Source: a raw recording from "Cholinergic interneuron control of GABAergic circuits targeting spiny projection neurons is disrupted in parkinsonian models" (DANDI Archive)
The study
The authors ask how striatal cholinergic interneurons, which release acetylcholine, control GABAergic circuits targeting spiny projection neurons in healthy mice and Parkinson's disease models.

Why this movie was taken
It is one of many repeated trials measuring electrically evoked acetylcholine release in control and model mice; it was not chosen for its content and may be uneventful. It shows striatum in a live 280 µm sagittal slice from a male C57BL/6 Parkinson's-model mouse (mouse 2, slice 4, field 2, trial 3; metadata keyword: dopamine depletion). Two-photon imaging (920 nm) of GRAB-ACh3.0, a membrane sensor that brightens when it binds extracellular acetylcholine. Left: fluorescence, fixed linear contrast. Right: dF/F against the 3 s before the pulse, -20% (black) to +150% (white). The disc is 50 µm across; black corners and central dot are unscanned. Pixels 0.13 µm, enlarged 3x. The clip runs 0 to 10.84 s (212 frames, about 51 ms apart). One electrical pulse is logged at 4.95 s, from a bipolar electrode outside the field. Frames are smoothed 1-2-1 over three frames, which blurs fast timing, and spatially smoothed, more strongly on the right. Fine flicker is photon noise; motion and bleaching are uncorrected. No structures are labelled.

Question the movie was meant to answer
Does sensor fluorescence change around the single pulse in this field, and if so when, where, by how much and for how long?

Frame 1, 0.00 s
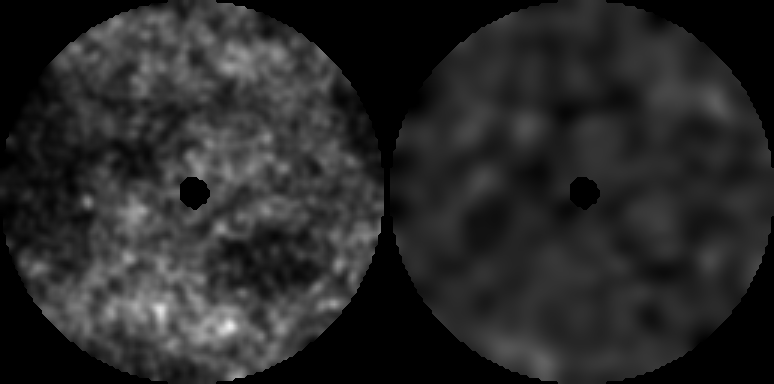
The striatal neuropil here is at rest, about five seconds before the pulse. Cholinergic interneurons make up only a few percent of striatal neurons, but each sends a dense axonal arbor through the tissue. In slices they often fire spontaneously, releasing acetylcholine that acts on muscarinic and nicotinic receptors until acetylcholinesterase breaks it down. Through these receptors acetylcholine shapes the GABAergic inputs to spiny projection neurons, and dopamine normally restrains the interneurons through D2 receptors, so dopamine depletion could alter release.

GRAB-ACh3.0, built on a muscarinic receptor scaffold, reports acetylcholine reaching the membranes that carry it. Its mottled fluorescence fits a mesh of fine sensor-bearing processes. The dim oval, roughly 8 by 13 µm, is probably a cell body whose interior lacks membrane sensor, and the larger dim area at the disc's edge may be a fibre bundle, a vessel or poorly expressing tissue.

The dF/F map averages about 6% above its reference, evenly over the field, with small scattered patches that look like noise, so no release event stands out. That small uniform excess could be sensor not yet bleached or a slightly higher acetylcholine tone; one frame cannot tell. Steady tone is in any case included in the baseline. The pulse will test how much acetylcholine local axons can release together, and how quickly it is cleared.

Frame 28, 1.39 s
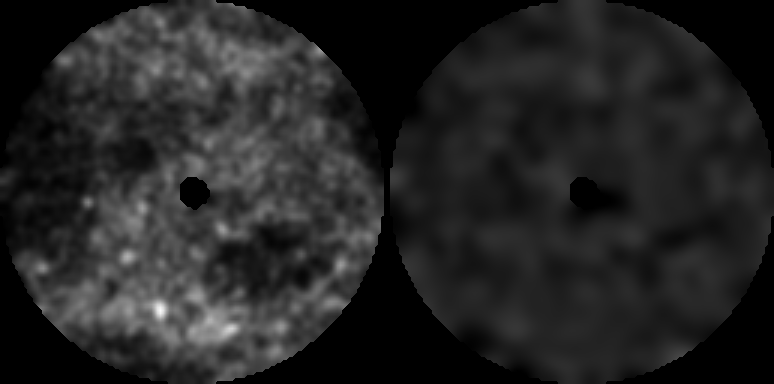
The striatal tissue stays at rest, and no acetylcholine transient stands out from the noise. The faint patches in the dF/F map shift from moment to moment instead of growing, spreading or fading in one place. The dark patch beside the unscanned centre appears only at the end and is probably noise or an effect of that edge, so it is not evidence of falling acetylcholine.

Beneath the flicker, GRAB-ACh3.0 is slowly fading: the field average slides from about 6% above reference to about 2%, with no step and by a similar amount in inner and outer tissue. Such a smooth, shared decline from the start of scanning is best explained by bleaching; other fields in this study, including one from a control mouse, start the same way. A slow fall in acetylcholine tone cannot be separated from it here. Interneurons may still be firing: unsynchronised release from scattered axonal sites, quickly hydrolysed by acetylcholinesterase, could give a steady tone or events too small to resolve. The dim cell-body-like oval and the bright processes hold their positions, so the tissue is stable for comparison after the pulse.

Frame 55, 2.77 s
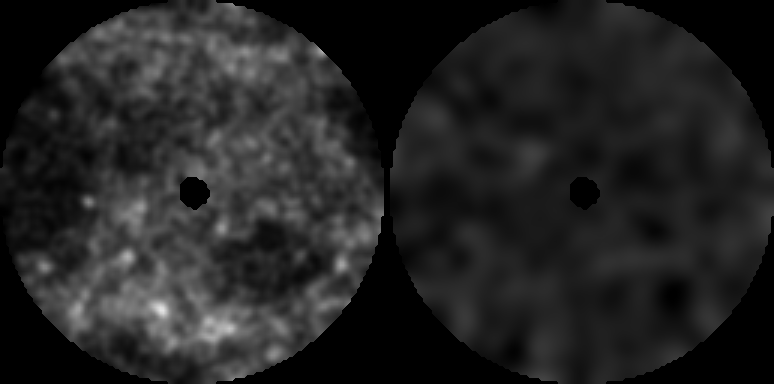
The striatum is still at rest, with no coordinated acetylcholine release in this field. The faint bright and dark patches in the dF/F map do not persist in one place from one sampled moment to the next, about 0.2 s apart. In other slices GRAB-ACh3.0 signals took about a second or longer to decay after electrical stimulation [PMC9363114], so a sizeable release event should linger at its site while it fades. These patches do not, which favours photon noise. The dark patch beside the unscanned centre, seen at 1.39 s, was gone by 1.85 s, supporting the earlier reading.

Any spontaneous interneuron firing is therefore probably too sparse, or too evenly spread across overlapping axons, to stand out here. The slow fade continues but is flattening, with the field average now within about 1% of reference. Since about 1.95 s the tissue has been within the reference period, so an average near zero is partly built in; the informative point is that no site departs from it in a sustained way.

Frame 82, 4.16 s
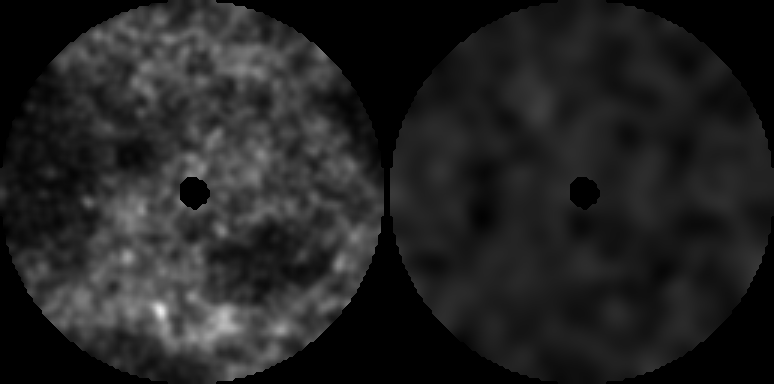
The striatal tissue stays at rest, with about 0.8 s to go before the pulse, and no site shows a sustained rise or fall in acetylcholine. The clearest excursion is a short dark patch in the dF/F map at 3.90 s, up and to one side of the unscanned centre, and it has gone by 4.16 s. It lies over dimly fluorescent tissue, where few photons make small count errors look like large fractional changes, so noise is more likely than a pause in interneuron firing. A real pause should also lower acetylcholine more broadly, because the axonal arbors overlap.

The bright spots in the neuropil and the dim cell-body-like oval keep their places, so the same membranes are still being sampled. This leaves a steady reference: a rise after the pulse that is shared across the neuropil and outlasts this flicker would point to synchronised release. Ongoing tonic release remains possible but cannot be read from dF/F.

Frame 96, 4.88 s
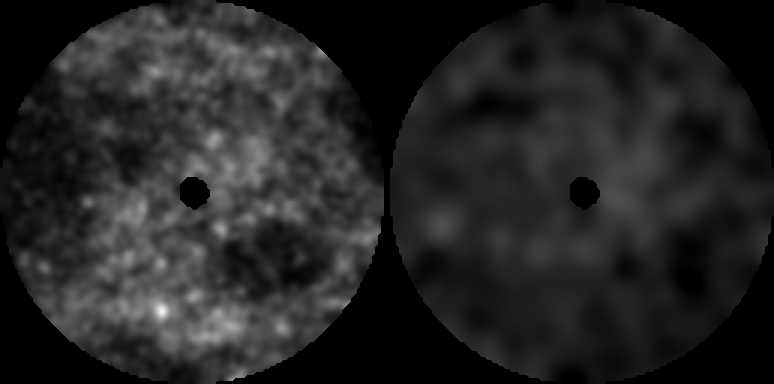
For most of this interval the striatum stays at rest, with only changing noise through 4.78 s. At 4.88 s acetylcholine appears to begin rising: GRAB-ACh3.0 brightens modestly, roughly 10 to 25% above reference, across a broad patch of neuropil around and beside the unscanned centre. Neighbouring bright patches merge there, unlike the earlier small, scattered flicker, while dark patches remain farther out.

The label precedes the logged pulse by about 70 ms, but the three-frame smoothing mixes in the next frame, whose scan could span the pulse. The likeliest reading is therefore the leading edge of evoked release carried backward, not release before stimulation. If the disc was scanned in a spiral, the central bias could reflect which part was sampled after the pulse, so it does not locate a release site.

A spontaneous event or unusually broad noise remains possible. Synchronised release from many cholinergic axons should strengthen and spread in the next frames; noise should vanish.

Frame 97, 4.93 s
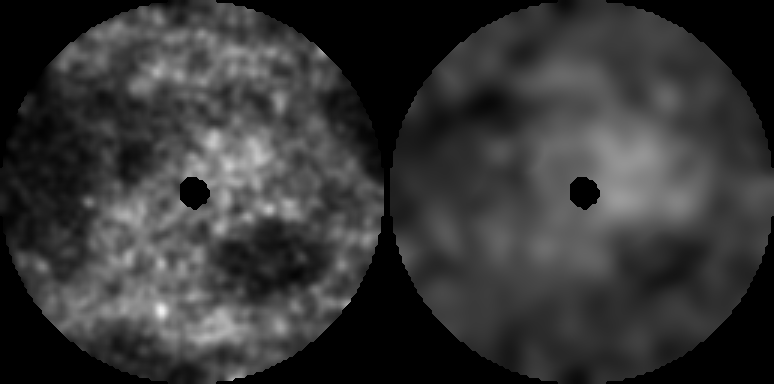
The striatal neuropil is now releasing acetylcholine in a coordinated way: the rise hinted at in the last frame has strengthened and spread, so noise is no longer a good explanation. GRAB-ACh3.0 reaches roughly 60 to 80% above reference in tissue beside the unscanned centre, up from about 25%, while much of the outer neuropil is only about 10 to 30% up. The pulse probably fires many cholinergic axons almost together, and their overlapping arbors release faster than acetylcholinesterase can clear.

The label still precedes the logged pulse by 20 ms, but this frame's scan and the smoothing can both include later signal. If the centre is scanned last, the central lead is partly scan order; its lopsidedness could reflect local release or sensor density, or noise, so outward spread of transmitter cannot be inferred. The cell-body-like oval stays near reference, as expected if its interior carries little membrane sensor.

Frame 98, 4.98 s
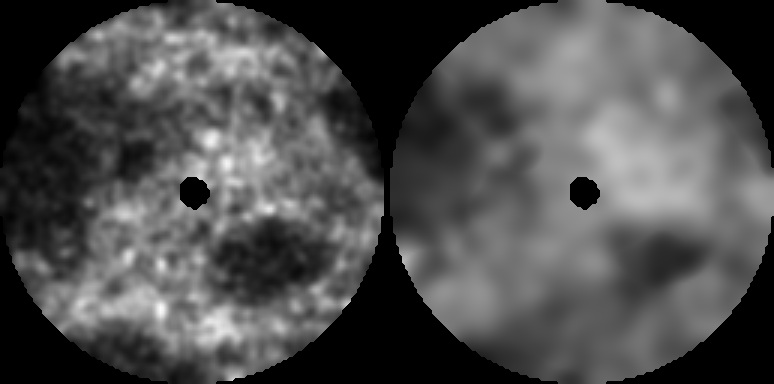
Acetylcholine release now fills most of the striatal neuropil. GRAB-ACh3.0 climbs to roughly 100% above reference beside the unscanned centre, and much of the outer neuropil jumps from about 10 to 30% to roughly 40 to 70%, brightening the raw fluorescence too. The outer tissue catching up within one frame supports scan order as part of the earlier central lead. Near-simultaneous release from many overlapping cholinergic axons would explain such a broad rise better than transmitter spreading from one site.

The same side of the centre stays strongest, at nearly twice the tissue on the opposite side, so local differences in release, or in how much of the fluorescence comes from responsive membrane sensor, probably contribute, although smoothing means consecutive frames share data. The cell-body-like oval responds much less, about 20%, as expected if much of its faint light is unresponsive background rather than membrane sensor. The dim area at the disc's edge also looks weak, but dF/F is damped over dim tissue: its raw fluorescence is up by about 25%, twice what the map shows. Neither weak spot proves that acetylcholine is absent nearby. The rise is still under way, and part of its slope reflects sensor binding and smoothing as well as release.

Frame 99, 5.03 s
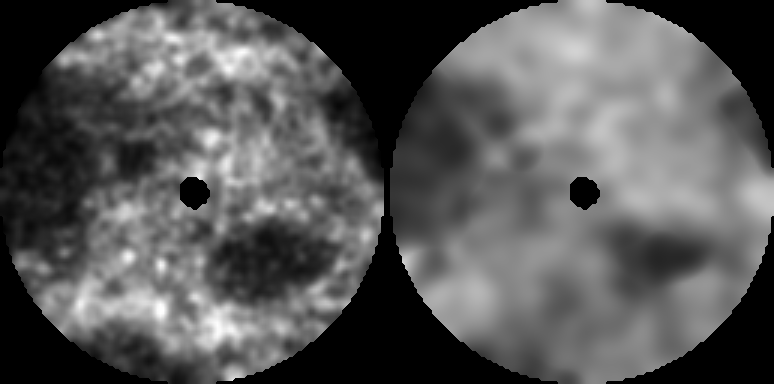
The acetylcholine response is levelling out across the striatal neuropil. The middle half of the neuropil, about 40 to 70% above reference a frame ago, is now about 55 to 85%, with a patch near one edge close to 115%, while the tissue beside the unscanned centre has stopped climbing and sits near 90 to 100%. Release from a single pulse has probably already ended, since axon terminals usually release within milliseconds; the remaining rise would then be GRAB-ACh3.0 still binding transmitter, plus smoothing.

The tissue around the centre flattens or dims slightly while the outer tissue still rises. Scan order explains this best: if the central tissue was scanned late enough in its frame to catch the first response, it peaks one frame sooner, so this is not evidence of faster clearance there. The response is nevertheless uneven. The neuropil on one side of the centre and toward one edge reaches about 80 to 90%, against roughly 50% on the centre's other side and in the brightest resting neuropil. These differences span many micrometres, too broad for photon noise, so release, sensor state or unresponsive background light probably varies between sites. The cell-body-like oval and the dim edge area still respond little on the map.

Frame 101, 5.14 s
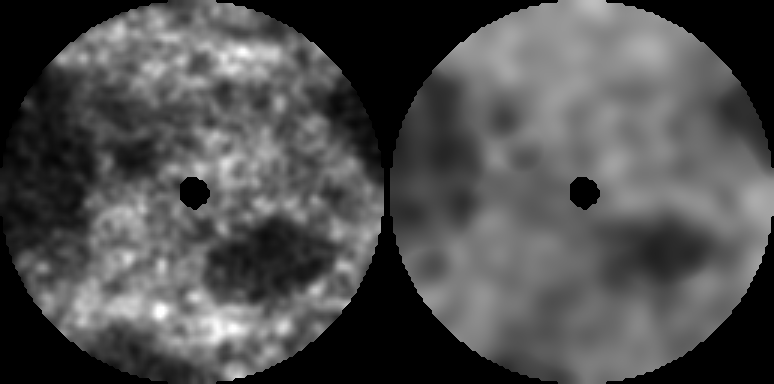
The striatal neuropil has passed its acetylcholine peak and is starting to recover. GRAB-ACh3.0 falls in both successive frames, from about 55 to 85% above reference across the middle half of the neuropil to roughly 45 to 70%, and the tissue beside the unscanned centre drops from about 90 to 100% to near 70 to 80%. The peak therefore lies around 5.03 s, within about 0.1 s of the pulse.

Acetylcholinesterase, dense in striatum, is probably hydrolysing transmitter while diffusion dilutes it, and no continuing release is keeping pace. Sites across most of the neuropil decline together, as expected if clearance acts everywhere. Bleaching cannot explain the fall: the slow fade before the pulse was only about 1 to 2% per second, and the signal has lost about 10% in a tenth of a second. Free acetylcholine has probably fallen further than the signal shows, because bound sensor takes time to release it.

The broad differences between sites persist as the signal falls, with the weaker side of the centre and the brightest resting neuropil still below the rest. The finer patchwork is partly noise, so local clearance rates cannot be compared by eye. The cell-body-like oval and the dim edge area remain weak responders.

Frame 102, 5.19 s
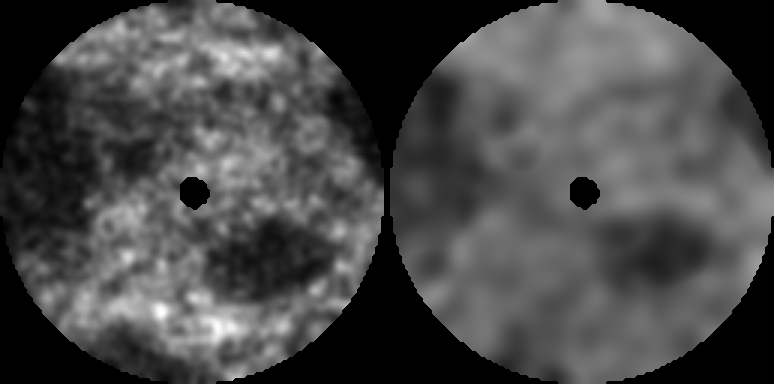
The striatal neuropil keeps recovering from the single acetylcholine pulse. GRAB-ACh3.0 slips from about 45 to 70% above reference to roughly 40 to 60% across the middle half of the neuropil, and the drop is shared by the outer tissue and the neuropil near the unscanned centre. No site brightens enough to suggest a second round of release, so acetylcholinesterase and diffusion probably still outpace any ongoing interneuron firing.

Losing about a seventh of the signal in one frame would, if it continued, give a decay over a few hundred milliseconds. That is faster than the 0.9 to 3.7 s quoted for this sensor after electrical stimulation in other slices [PMC9363114]. In striatal slices, inhibiting acetylcholinesterase lengthens the decay of evoked GRAB-ACh3.0 signals [PMC13449880], so the time course can report clearance as well as sensor unbinding. This slope mixes the two and cannot by itself show whether dopamine depletion alters clearance.

Two small weak spots up and to one side of the centre persist, over fairly dim tissue. Damping of dF/F over dim tissue could weaken them, and adjacent smoothed frames share data, so persistence across one step is weak evidence.

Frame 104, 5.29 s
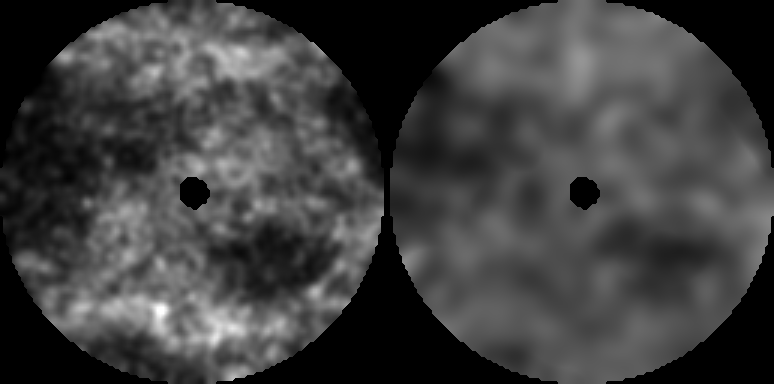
The striatal neuropil has now lost nearly half of its acetylcholine signal. GRAB-ACh3.0 falls through both frames, from about 40 to 60% above reference to roughly 30 to 45% across the middle half of the neuropil, and the raw fluorescence dims too. About 54% of the peak remains a quarter of a second after it, so the half-decay time is a little longer, near 0.3 s. Other fields in this study, one from a control mouse and one from this same mouse, halve in about 0.15 s with the same sensor. Sensor unbinding alone is therefore unlikely to set the slope here; acetylcholine probably stays around the sensor somewhat longer, through more release, slower hydrolysis or slower diffusion, and these cannot be told apart.

The decline is shared by most of the neuropil, so clearance looks field-wide. A narrow streak in the outer neuropil stays brighter, near 60%, but shared smoothing and photon noise could explain it without lingering release. Of the two weak spots noted earlier, one blends into a broader dim patch and the other gives way to a new spot nearer the centre, so they are poor evidence for sensor-poor sites. The cell-body-like oval stands out less, mainly because its surroundings are falling toward its low level.

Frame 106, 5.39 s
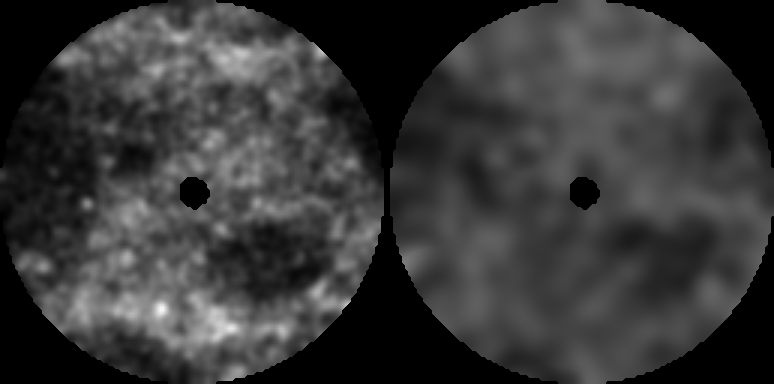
The striatal neuropil keeps returning toward rest, and no further acetylcholine release is apparent. GRAB-ACh3.0 slides from about 30 to 45% above reference to roughly 20 to 35% across the middle half of the neuropil, with the raw fluorescence dimming only slightly. The absolute loss is smaller than over the preceding 0.1 s, while the fractional loss, about a quarter, is the same. That fits an approximately exponential decay, in which removal of transmitter by acetylcholinesterase and diffusion and release of transmitter by the sensor are combined. This curve cannot separate them.

The brighter streak in the outer neuropil fades into its surroundings, which favours noise over lingering release there. A small spot nearby stays relatively bright for two frames, but those share smoothed data, so it is not good evidence of a new release site. The cell-body-like oval remains near reference, and the surrounding neuropil is still above it, so recovery is incomplete about 0.44 s after the pulse.

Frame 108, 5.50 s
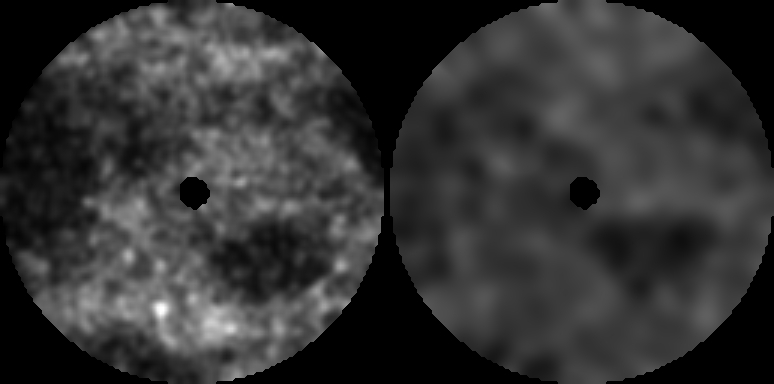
The striatal neuropil is still recovering, but more slowly, and no new acetylcholine release is apparent. GRAB-ACh3.0 slips from about 20 to 35% above reference to roughly 15 to 30% across the middle half of the neuropil, a loss now close to the flicker between neighbouring frames. The shrinking steps continue the roughly exponential decay: acetylcholinesterase and diffusion are probably removing what is left of the evoked transmitter while the sensor lets go of its own.

A small spot about 11 µm from the unscanned centre, toward the dim edge area, brightens at 5.45 s and is fading by 5.50 s. It lies over dim tissue, so photon noise is likelier than local release. The relatively bright spot noted earlier in the outer neuropil has gone, which also favours noise there.

The upper part of the cell-body-like oval falls to about reference and stands out again from the neuropil around it. That contrast shows the sensor-bearing processes still carry residual signal about 0.55 s after the pulse.

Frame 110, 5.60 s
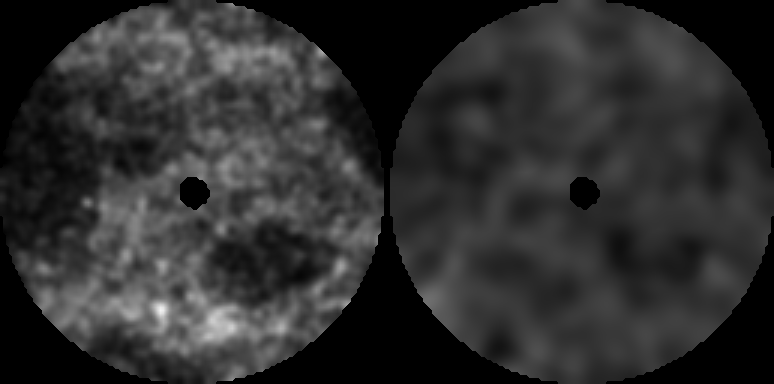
The striatal neuropil is close to rest, with only a small residue of the acetylcholine response left. GRAB-ACh3.0 eases from about 15 to 30% above reference to roughly 10 to 20% across the middle half of the neuropil, most clearly between the unscanned centre and the outer edge. From an average neuropil peak near 70%, an exponential with a time constant of about 0.37 s, or halving every 0.26 s, predicts about 15% by now, which is what remains. Nothing here yet requires a slow tail of transmitter or continued release, although a small tail could hide in the noise.

The cell-body-like oval separates less cleanly from its surroundings in the dF/F map, breaking into smaller dark patches as the neuropil falls toward its level. A patch at the disc's edge stays slightly brighter, but it is no larger than earlier flicker. About 0.65 s after the pulse, acetylcholinesterase and diffusion have probably cleared most evoked transmitter, and no second release is apparent.

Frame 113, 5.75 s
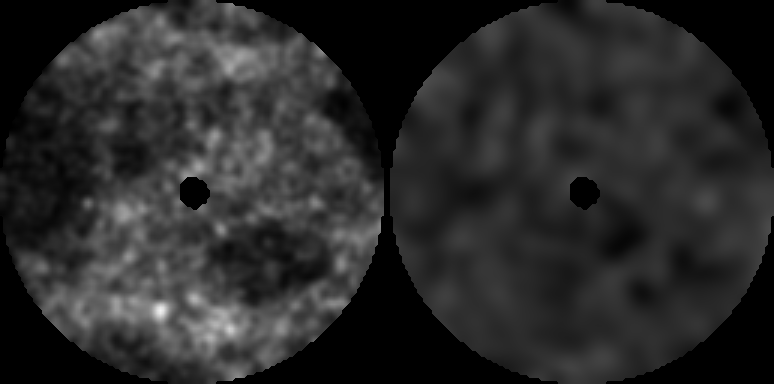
The striatal neuropil is now almost back to rest, about 0.8 s after the pulse. GRAB-ACh3.0 eases from about 10 to 20% above reference to roughly 5 to 13% across the middle half of the neuropil, with the small losses spread across the field. The same decay, with its 0.37 s time constant, predicts about 10% here, so the single-exponential description still holds and no prolonged acetylcholine tail is needed to explain it. At any one site the residue is now comparable with the flicker, though the field average is still clearly raised.

Dark patches within the cell-body-like oval, most clearly at its end nearest the unscanned centre, dip slightly below reference. Low photon counts there are a likelier explanation than acetylcholine falling below its resting tone; dips of this size occurred in the same spot before the pulse. In other work, cholinergic interneurons can pause after synchronous activation, but a pause should darken the sensor-rich neuropil too, and it stays at or above reference. The brighter patch noted at the edge fades, again favouring noise.

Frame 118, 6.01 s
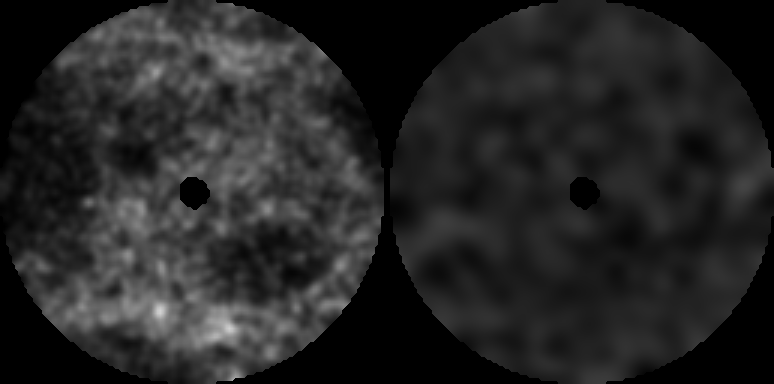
The striatal neuropil has essentially returned to rest about 1.06 s after the pulse. GRAB-ACh3.0 eases from a field average near 8% above reference to about 2%, with individual sites mostly between -5 and +10%, and the loss is spread over the field. The 0.37 s decay predicts about 5% here; the slightly lower value is expected, because the baseline itself has been fading slowly since scanning began. Acetylcholinesterase and diffusion have therefore probably cleared the evoked transmitter, and the sensor has let most of it go. Allowing for the fade, a few percent of the response may still remain.

The dip at the end of the cell-body-like oval nearest the unscanned centre weakens by 5.91 s but does not disappear. It is no larger than that patch's flicker before the pulse, so low counts are likelier than a fall in acetylcholine. Another dark spot develops in the outer neuropil while a brighter streak appears nearby at the edge. These opposite, local changes favour noise over an interneuron pause or renewed release.

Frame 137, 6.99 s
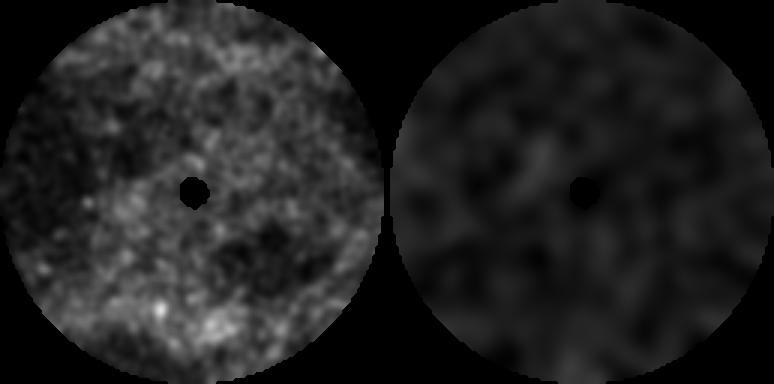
The striatal neuropil stays at rest through about 2 s after the pulse. GRAB-ACh3.0 slides smoothly from a field average about 2% above reference to about 2% below it, as the last of the evoked signal leaves the sensor and the slow fade seen before the pulse carries on beneath it. That fade alone puts the resting level slightly below a reference taken 2 to 5 s earlier, so the small negative value needs no fall in acetylcholine. A brief, clear pause of the cholinergic interneurons should show as a dip of its own, and none stands out; one of a percent or so could be hidden.

The spot at the end of the cell-body-like oval returns close to reference around 6.37 s, then dips again near 6.78 s and recovers, so it fluctuates as low counts would and does not mark a lasting fall. Brief bright patches appear at different sites and do not persist, giving no evidence of renewed release.

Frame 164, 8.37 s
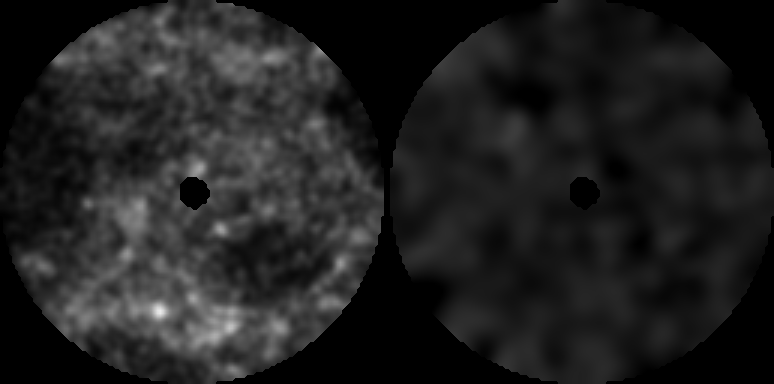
The striatal neuropil stays at rest through about 3.4 s after the pulse, with no renewed acetylcholine release. GRAB-ACh3.0 keeps drifting down very slowly, from about 2% to nearly 4% below reference across the field, without a step or a rebound. In slices from healthy mice, cholinergic interneuron pauses after brief thalamic activation last roughly 0.6 to 0.75 s after one or two spikes [PMC12187130], so a pause after this pulse should have ended by now. A smooth decline that began before the pulse fits bleaching, perhaps with slight focus drift, much better, although a slow fall in acetylcholine tone cannot be excluded.

The strongest local dips, between the unscanned centre and the dim edge area at 8.12 s and farther out at 8.37 s, do not persist at one site. They lie over dim tissue, so photon noise is likelier than local loss of transmitter. The cell-body-like oval and the brightest neuropil spots keep their places, which argues against large lateral movement but does not exclude a small focus shift.

